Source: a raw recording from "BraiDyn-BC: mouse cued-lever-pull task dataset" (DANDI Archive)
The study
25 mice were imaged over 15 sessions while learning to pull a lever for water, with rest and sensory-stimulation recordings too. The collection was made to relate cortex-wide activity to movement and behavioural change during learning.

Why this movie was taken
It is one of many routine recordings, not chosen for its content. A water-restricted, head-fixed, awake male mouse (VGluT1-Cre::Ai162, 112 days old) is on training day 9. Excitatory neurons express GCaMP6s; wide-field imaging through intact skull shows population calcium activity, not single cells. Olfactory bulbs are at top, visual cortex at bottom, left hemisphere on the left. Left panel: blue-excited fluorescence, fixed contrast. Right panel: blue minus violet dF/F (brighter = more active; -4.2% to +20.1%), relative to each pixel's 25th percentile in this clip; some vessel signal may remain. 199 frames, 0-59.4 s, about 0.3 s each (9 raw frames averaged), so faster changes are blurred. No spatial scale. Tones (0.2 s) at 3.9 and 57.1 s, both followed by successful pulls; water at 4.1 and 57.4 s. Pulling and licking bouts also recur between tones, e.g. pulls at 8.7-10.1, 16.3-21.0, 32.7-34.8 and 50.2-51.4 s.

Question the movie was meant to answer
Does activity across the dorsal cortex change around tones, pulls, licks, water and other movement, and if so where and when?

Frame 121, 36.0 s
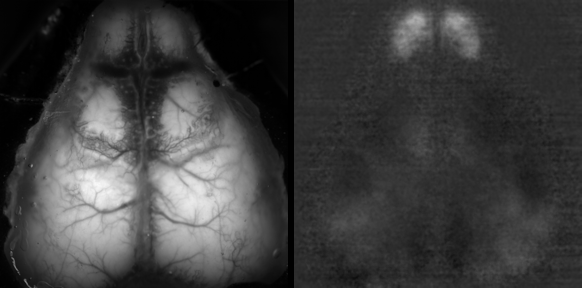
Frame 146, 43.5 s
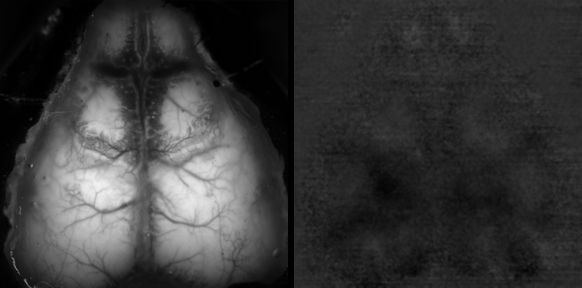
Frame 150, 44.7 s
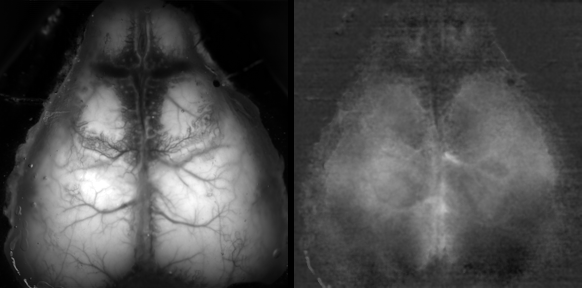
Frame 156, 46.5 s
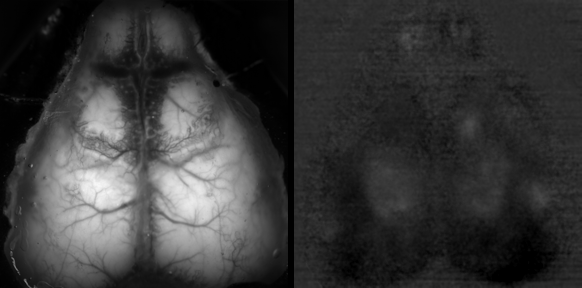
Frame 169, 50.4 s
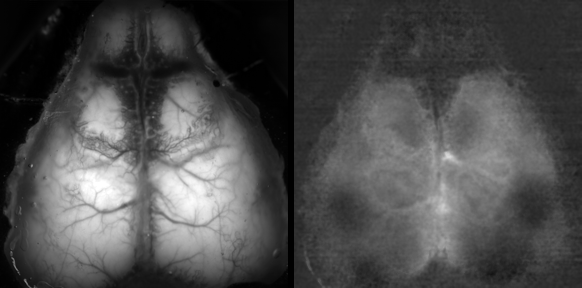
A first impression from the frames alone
Visual cortex and bulbs shift together from mostly raised to often suppressed about two thirds of the way through. Frames: up to about 36 s visual cortex is often active or last to quieten (0.0, 11.7, 17.4, 21.9, 32.1 s) and the bulbs are often bright. From 39.0 s visual cortex is repeatedly below baseline (39.0, 44.1, 46.5, 49.2, 55.8 s), even while frontal and somatosensory cortex are active (40.5, 44.7 s), and the bulbs sink far below baseline (39.0-40.5, 55.8-57.6 s). The notes describe single dips, not a change of regime. Inference: a slow change in arousal, gaze, sniffing or engagement could alter which areas join a bout. The bulbs brighten briefly at 45.6 s and visual cortex brightens at 51.3-51.6 s, so it is a bias, not a lock. Slow drift in blood volume or indicator baseline could mimic it.

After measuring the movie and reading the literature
Visual cortex and bulbs quieten, partly with movement
In one mouse, visual cortex and both olfactory bulbs average 4 to 6 percentage points lower after about 37 seconds of a one-minute clip; roughly half of the fall, perhaps more, goes with the mouse moving less, and the cause of the rest is untested.

Pupil, breathing, true violet frames and the full session were not available, so the proposed causes are untested. What is seen is an average difference in one clip. Both bulbs fall from 4.9 to about 0.4 % and both visual cortices from 4.6-5.6 to about 0.7 and -0.2 %, 4 of 4 regions, whereas M2 hardly changes. Blue light alone shows it; the image neither shifts nor blurs.

A change of regime is not shown. With phase surrogates the step is not significant (p 0.34 bulbs, 0.09 V1), though a more liberal null gives 0.045 and 0 of 400. V1 already dips below zero between early bouts; bout amplitude does not differ, but pre-bout troughs are lower. Averaging cannot create it; the choice of one minute in 30 and its own 25th-percentile baseline can make slow wandering look like a step into 'suppression'. Display clipping makes the fall slightly too small.

The mouse moves less in the second part: load sensor 1.15 to 0.77, pulling 35 to 20 % of the time, licking 22 to 14 %. A leaky movement average leaves about a fifth of the gap in-sample. That flatters it. Trained on the early part, it predicts 73 % of the bulb fall and 56 % of the V1 fall, with late V1 below prediction in 12 of 12 bins and bulbs in 9 of 12. With the time constant from the other five movies about half the gap remains. M2 is above prediction in 11 of 12. So movement plausibly accounts for about half or more, and an extra offset is left, which may be a slow fluctuation or a change of state.

In other movies, movement is correlated with the bulbs in 6 of 6 and V1 in 5 of 6, this clip included. But the joint fall recurs in only 1 of 5 (other3), where movement explains little; in 3 of 5 both rise and in one they diverge. The time constants differ between movies, so I drop the idea of a general slow memory in these areas.

The nearest paper opened is the source: olfactory bulb and primary visual cortex have traces closely matching pupil dilation and MOs recovers quickly. Area-dependent arousal and engagement effects on cortex, and state-dependent bulb activity, are known. Left as new is one clip's offset. Verdict: the average difference is real, 'regime' and 'suppressed' are overstated, and arousal or engagement is reasonable in kind but untested.

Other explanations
(a) Slow fluctuation in a 1-min excerpt without a state change (about 25 %): FOR phase-surrogate p 0.34 and 0.09, wandering block means, shifts of similar or larger size in 3 of 5 other movies and smaller ones in 2; AGAINST AR(2) p 0.045 and 0 of 400, and lower troughs. (b) A real extra drop in arousal, engagement, gaze or sniffing beyond movement (about 15 %): FOR held-out V1 below prediction in 12 of 12 bins, bulb-V1 correlation 0.58 and 0.52 within each part; AGAINST 12-bin result is one offset in one clip, not 12 independent tests; bulbs 9 of 12; pulls and licks continue and the 57.1 s trial succeeds. Needs pupil, eyelid and nose video. (c) Haemodynamics (about 3 %): AGAINST blue alone shows it and inferred violet does not follow; true violet not tested. (d) Bleaching, drift or focus (about 2 %): AGAINST regional map, nearly flat M2, rises in 3 of 5 movies, tiny shift. (e) Clip-local baseline: makes late values look 'suppressed', cannot make the difference between parts.

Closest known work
NEAREST, opened: PMC12307678, same dataset. Same: OB and VISp grouped by pupil-like traces, MOs different. Differs: lever-aligned in one session. Left as new: only a description of one clip, an offset in bulbs and V1 that movement predicts incompletely. PMC11209646 (opened at passages): wide-field voltage follows pupil back to V1; no bulb data in passages read. PMC5883328 (opened at passages): arousal effects depend on area, V1 depolarises then hyperpolarises; voltage, no bulb. PMC7758730 (opened at passages): wide-field calcium state follows engagement, measured as 3-6 Hz power, not level. PMC7378796 (opened at passages): sniff pattern and bulb activity depend on brain state, anaesthetised versus awake. PMC10238096, PMC8853659, PMC11093384: not opened, abstract openings only.

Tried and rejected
Shift, blur, repeated frames: excluded. Blue alone and inferred violet: no haemodynamic cause seen. Leaving out long early bouts: gap remains. Regressing out cortex: steps of 1.9-2.2 remain but are not significant (p 0.12-0.79). Short-lag movement regression: leaves 45-48 %. Rejected from my first draft: 'movement explains about 80 %' (in-sample with tau chosen on the same 30 bins; 56-73 % held out, about half with tau from other movies), 'long memory in bulbs and V1, short in M2' (not consistent over 6 movies), and 'all shifts in other movies look movement-linked' (over half explained in only 3 of 5 bulbs, 2 of 5 V1). Not testable here: whole-session baseline, pupil, eyelid, respiration, true violet.

